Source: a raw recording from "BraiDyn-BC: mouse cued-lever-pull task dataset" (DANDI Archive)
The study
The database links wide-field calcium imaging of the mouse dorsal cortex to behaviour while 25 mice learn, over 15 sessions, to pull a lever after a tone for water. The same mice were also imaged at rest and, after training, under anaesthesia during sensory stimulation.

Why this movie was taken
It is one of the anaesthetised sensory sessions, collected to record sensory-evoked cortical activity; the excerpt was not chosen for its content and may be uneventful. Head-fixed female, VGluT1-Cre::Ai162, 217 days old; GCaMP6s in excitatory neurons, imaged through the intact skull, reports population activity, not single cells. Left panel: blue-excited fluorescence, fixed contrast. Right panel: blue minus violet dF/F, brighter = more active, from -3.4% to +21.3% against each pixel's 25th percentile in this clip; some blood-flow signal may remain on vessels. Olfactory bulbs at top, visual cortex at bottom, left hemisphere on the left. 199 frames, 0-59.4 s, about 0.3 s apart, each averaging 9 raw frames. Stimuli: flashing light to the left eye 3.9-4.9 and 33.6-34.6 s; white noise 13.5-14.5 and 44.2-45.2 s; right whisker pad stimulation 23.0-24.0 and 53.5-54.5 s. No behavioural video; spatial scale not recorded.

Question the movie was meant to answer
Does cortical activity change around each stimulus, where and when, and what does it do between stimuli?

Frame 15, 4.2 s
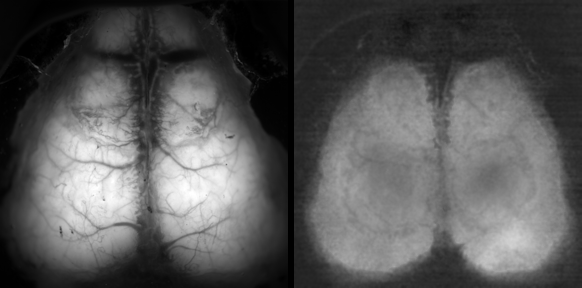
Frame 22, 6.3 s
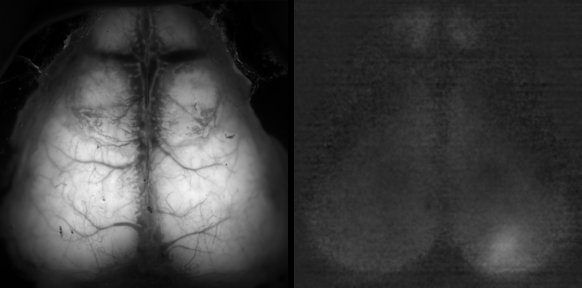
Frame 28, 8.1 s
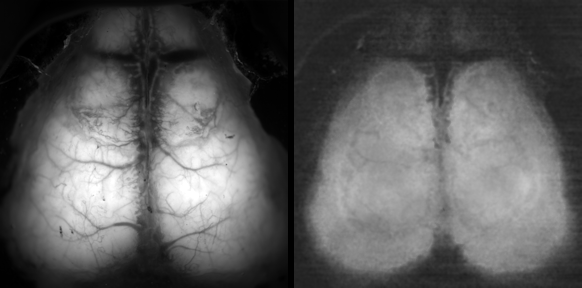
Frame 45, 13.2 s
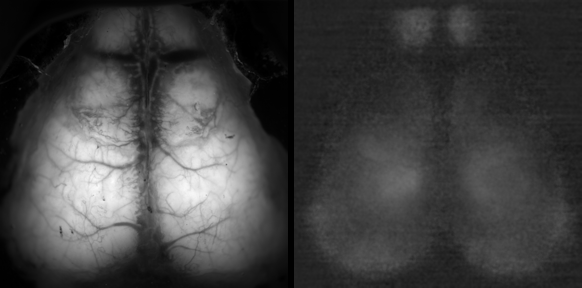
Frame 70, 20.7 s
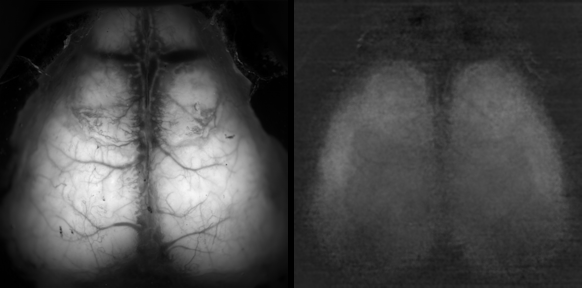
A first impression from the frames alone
Stimulus-linked activity repeatedly starts 0.3-0.6 s before the listed onset, suggesting a timestamp offset. Seen: right visual cortex is up at 3.3 s (flash listed 3.9) and focal by 33.0-33.3 s (listed 33.6). Parietal foci appear at 13.2 s (noise listed 13.5). Whisker-linked states rise at 22.5 and 53.1 s (listed 23.0 and 53.5). Five of six stimuli share a lead of similar sign and size; the second noise has no state. Inference: chance overlap with a rhythm of roughly 3 s should scatter the leads around zero, so a constant clock or cropping offset is at least as plausible as coincidence. An offset would turn several apparently spontaneous starts into evoked ones, and the first noise would count as a possible response again. Two trials per stimulus cannot settle this.

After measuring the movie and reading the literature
Brain responses appear before the listed stimulus times
In this one clip, the expected brain area becomes active about half a second before four of six stimuli are listed as starting, which most likely means that the listed times and the image frames are misaligned by roughly 0.6 to 1 s, although four trials cannot rule out coincidence.

Two things come first. The test that would settle this, reading the session's stimulus, LED and camera pulses and aligning all its trials, could not be run. And a stricter null weakens the case: keeping the spacing of events gives p = 0.035 with a 1 s search and 0.069 with 2 s, though no lower value is possible in one minute of data.

Under this anaesthesia the cortex enters a widespread active state every few seconds (median 2.7 s), so brightness near a stimulus means little. Side and place mean more: left-eye light should favour right visual cortex and right-whisker vibration left barrel cortex, as the source paper reports. I timed each area against its mirror image.

Seen in 4 of 6 stimuli: right visual cortex rises from 3.3 s for a flash listed at 3.9 s and from 33.0 s for one listed at 33.6 s; a left-barrel bias appears at 52.8 s for a stimulus listed at 53.5 s; and at the whisker stimulus listed at 23.0 s an active state begins at 22.5 s, weakly biased to the left, its largest lateral step following at 23.1 s. Neither of the 2 noise trials gives usable timing. The four agree best at -0.6 s, for 27 of 27 region choices and whichever trial is dropped.

In 2 of 2 other anaesthetised mice the pooled lag is +0.3 s. One of these clips starts at a later raw frame, so a shared rate error is ruled out. Template matching gives shifts of -1.0 and -0.6 s against the two, so the size is uncertain.

Several measurements go against this reading. The flashes alone fit +1.2 s as well as -0.6 s (3.03 and 3.04), and another mouse's only flash also shows a late step. The control mice differ from each other in response shape, and their lags move when a trial is dropped.

A misalignment confined to this session or clip is my preferred inference, at about 75%. Its cause is untested. Averaging nine frames can shift an onset by at most 0.3 s and is shared by all clips, but cutting the excerpt could produce the whole effect, and so could lost frames in the recording. Coincidence with spontaneous states is the main rival, at about 22%; anticipation is very unlikely in an anaesthetised animal.

The nearest papers opened are the source, which gives no sensory latencies in the passages read, and PMC9722264, where evoked waves vary with the time since the last spontaneous wave. What is left as new is a negative lag in one clip: a data-quality note, not biology.

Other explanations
1. Chance overlap with spontaneous up-states: about 22%. For: median interval 2.7 s, only four trials, circular p 0.035-0.069, and the late flash step at +1.2 s could be the true response, like that of rec_16130892's only flash at about +1.4 s. Against: the right side or area at one lag in 4 of 4 trials; whisker has no step at +1.2 s (-0.66).
2. A rate or conversion error shared by all movies: about 1%. rec_16130754 starts at raw frame 18640, later than 14949 here, and does not lead.
3. Event assignment to the earlier 30 Hz frame (at most 33 ms) or 9-frame averaging (at most 0.3 s): too small alone, and shared by all movies.
4. Anticipation: about 1%. Anaesthetised, intervals stated to be random.
5. Device cue before the TTL: about 1%. Does not explain right visual cortex before a left-eye LED.
6. Display scaling, motion, repeated frames: mirror-ROI differences cancel global change; no identical frames in the left panel, which cannot show missing raw frames. No LED leak could be isolated.

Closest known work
PMC12307678 (opened, passages), nearest: same dataset, same areas per modality. Differs: no onset timing for sensory sessions, no offset reported. What is left as new is only the negative lag in this one clip.
PMC9722264 (opened, passages): in mouse slow-wave states, stimuli evoke large cortical waves, variable because of refractory periods after spontaneous waves (about 2 s). Same: wide stimulus-triggered waves and variable responses, which also supports the chance rival. Differs: isoflurane; responses described as following the stimulus, no negative lag in the passages read. It compares real with shuffled stimulus onsets within 2 s, the kind of test needed here over many trials.
PMC3504086, PMC5401891 (abstracts only): evoked bursts and slow-wave repertoires under anaesthesia.
PMC13738511 (opened, keywords not found in the short text available): no timing note.
Two searches on timestamp misalignment or dropped frames found nothing on this dataset.

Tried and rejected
Uniform clock drift (rejected by rec_16130754). Dark-pixel LED leak as an independent marker (follows the cortical signal). Noise-evoked parietal onset as a fifth marker (best lags 0.0, -1.8, +0.7 s in the three movies). Global up-state onsets alone: nearest-onset lags -0.6, -0.5, +0.6, -0.4 s, mixed. ROI choice as the cause (27/27 the same). One influential trial as the cause (4/4 leave-one-out the same). The independent-time p value as sole evidence: withdrawn, because the spacing-preserving null gives 0.035-0.069. ROIs were placed after inspecting the maps.

